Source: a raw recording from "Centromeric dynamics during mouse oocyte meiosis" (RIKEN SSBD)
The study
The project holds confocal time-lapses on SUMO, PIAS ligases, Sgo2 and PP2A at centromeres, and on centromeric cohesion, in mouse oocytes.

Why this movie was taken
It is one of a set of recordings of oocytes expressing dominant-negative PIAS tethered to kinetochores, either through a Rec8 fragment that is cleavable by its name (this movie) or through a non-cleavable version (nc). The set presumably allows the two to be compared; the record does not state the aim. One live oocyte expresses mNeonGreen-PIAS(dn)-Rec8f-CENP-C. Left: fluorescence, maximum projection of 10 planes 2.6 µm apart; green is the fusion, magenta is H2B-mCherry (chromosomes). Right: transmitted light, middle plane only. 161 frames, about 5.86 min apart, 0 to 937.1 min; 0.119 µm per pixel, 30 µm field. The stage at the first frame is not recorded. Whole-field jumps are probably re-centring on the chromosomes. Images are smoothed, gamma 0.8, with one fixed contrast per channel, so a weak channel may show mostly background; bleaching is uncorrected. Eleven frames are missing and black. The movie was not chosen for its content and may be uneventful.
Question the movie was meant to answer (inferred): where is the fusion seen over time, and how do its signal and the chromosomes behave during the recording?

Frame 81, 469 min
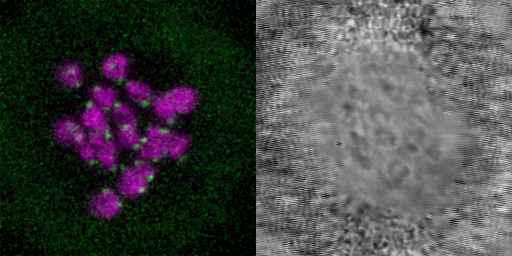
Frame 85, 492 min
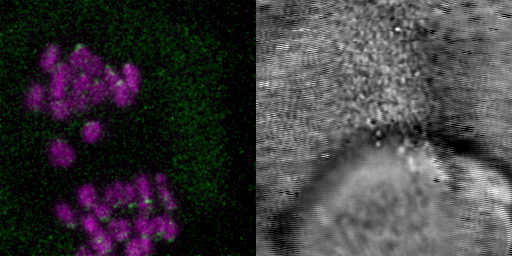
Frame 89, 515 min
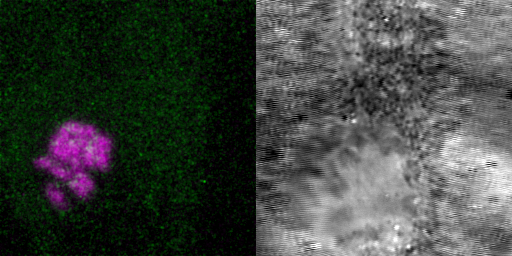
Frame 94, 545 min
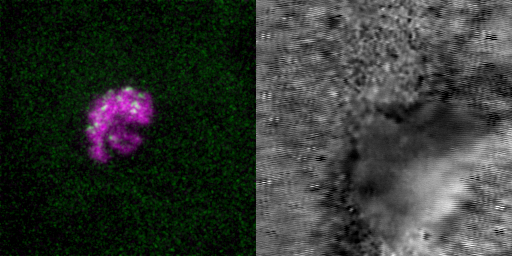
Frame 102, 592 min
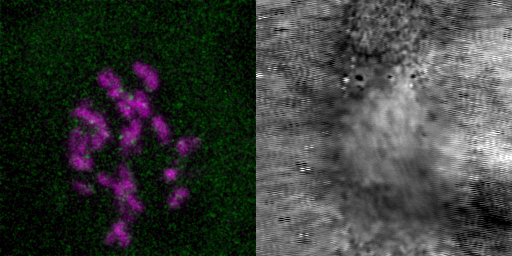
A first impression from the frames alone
Centromeric fusion dips after homologues part, then returns within about 40 min. Seen: foci are still present on both sets at 492 min, nearly vanish by 504 min, and are sharp again on the convex side of the cluster by 545 min. Inference: separase could cut the Rec8 linker on already loaded fusion, and intact protein could then reload on CENP-C sites once separase is inhibited again. Tethered inhibition would then be relieved only briefly. The loss comes after the homologues part, not with it, so either the linker is cut later than arm Rec8 or the dip is partly optical, from crowding, depth or tilt. My earlier comparison found that non-cleavable foci also dip but recover more strongly, which favours some cleavage without proving it.

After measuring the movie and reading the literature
Centromere tag brightens between divisions; cutting unproven
In this mouse egg cell a glowing centromere tag is weak from the moment chromosome pairs part and bright again within an hour, but a low is also seen in two of three cells with the version made not to be cut, so cutting and reloading remain unproven.

The decisive tests cannot be run here: 3D intensity per centromere, a separase sensor, and photoconversion. What follows is projection-based, and the cause of the low is untested.

In this oocyte the tagged fusion at centromeres is weak as homologues part and bright again 40-60 min later. Focus contrast is 0.49 of the metaphase level at anaphase onset, 0.43-0.51 in four of the next five frames, 0.31 in frame 87, and 1.08-1.17 in frames 94 and 96-98. Focus flux per H2B tells the same story. So a low and a recovery exist. The first reader's timing does not hold: the fall is under way before onset and complete at onset, not after separation. The 'vanishing' at 504 min is one frame in which H2B is also blurred, and a 1.5-pixel blur of frame 85 gives its value. Blur does not explain the dim foci at onset, when H2B is sharp.

Is it cleavage? A low in clean frames occurs in 3 of 3 cleavable oocytes and in 2 of 3 non-cleavable ones, one of these resting on a single frame and the other weak. The third, L13, has a black onset frame and a clean value of 1.12 at 12 min, which goes against a universal dip. Cleavable L46 has recovered by 18 min, which goes against a lasting cleavage effect. The main oocyte's low at 7-35 min is unmatched in the 5 other movies.

Other results lean towards cleavage. Per H2B, focus flux at 45-80 min is 1.07, 0.97 and 1.28 in cleavable oocytes, against 1.66 and 1.39 in the two non-cleavable retained sets; the third non-cleavable trace, 1.02, appears to follow the polar-body set. At 180-250 min the values are 0.45, 0.36, 0.15 against 0.69, 0.56, 0.43. The groups overlap slightly, n is three each, and expression level is uncontrolled.

Projection could have produced much of the pattern: small foci in a 2.6 µm-step stack, moving sets, depth and overlap all change peak brightness. Edge-cropped frames gave false dips and were left out. I therefore give a non-cleavage, largely optical onset low 0.55 and partial cleavage with reloading 0.30.

The nearest result I opened is PMC12436617, where a separase sensor leaves chromosomes around anaphase I. Centromeric REC8 is reported cut late, after late telophase I is reached (PMC8629431). What may be left as new is the return of a cleavable tether to centromeres between the divisions, in 3 of 3 cleavable oocytes. The likely source, Ding et al. 2018, could not be read and may already show it.

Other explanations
1. Partial separase cleavage at anaphase onset, then reloading of intact fusion: 0.30. For: longest low is in a cleavable oocyte; cleavable values per H2B tend to be lower afterwards; L13 non-cleavable shows no clean low. Against: lows in 2 of 3 non-cleavable; L46 recovers by 18 min; the fall in the main movie is under way before onset (0.75 of flux per H2B in the two preceding frames). Differences in expression level between oocytes could give the same spread.
2. Construct-independent unloading of the CENP-C-based fusion at onset, then rebinding: 0.12. For: sharp H2B at onset in L9, L7 and main. Against: integrated green per H2B shows no lasting drop; L13.
3. Crowding of foci alone: 0.03. Could contribute to the rise, not to the low in spread chromosomes.

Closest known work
Nearest opened: PMC12436617 (passages). A chromosome-localised Scc1 sensor in mouse oocytes loses YFP from chromosomes when separase acts around anaphase I, and separase is then inhibited again. Same: tethered cleavable reporter, same stage. Differs: other tether and substrate; no return of signal in the passages read. 
PMC8629431 (passages): centromeric REC8 is protected until late telophase I, then cleaved; CENP-C DNA-binding sequence used as a tether for TEV protease. Differs: endogenous REC8, no PIAS. 
PMC9656630 (passages): reviews Scc1 and Rec8 separase biosensors. 
PMC4412405 (abstract only): C. elegans CPAR-1 lost at anaphase I. 
Ding et al. 2018: not opened. 
Left as possibly new: only the return of focus signal between the divisions with a cleavable tether; the unread source may already show it.

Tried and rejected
Corrected from my first draft: '5 of 5 repeat' (L13 has no clean low), 'artefact' as the verdict (blur was tested for one frame only), and 'green rises 1.5 to 3 times' as a general binding claim. That rise is in integrated green per H2B, 6 of 6 movies, but focus flux per H2B at 45-80 min is only 0.97-1.66, about unchanged in 3 of 6 (main, L46, L7).
Fixed top-15 peaks: pooled sets bias the fall; replaced. Frames with the set cut by the field edge (L9 6-18 min, L13 6 and 18-35 min, L7 6-12 min, L34 11-22 min) give false dips; excluded. L7 early frames appear to follow the polar-body set, so it is a poor control for the retained set until frame 92. Bleaching alone cannot make a signal return.

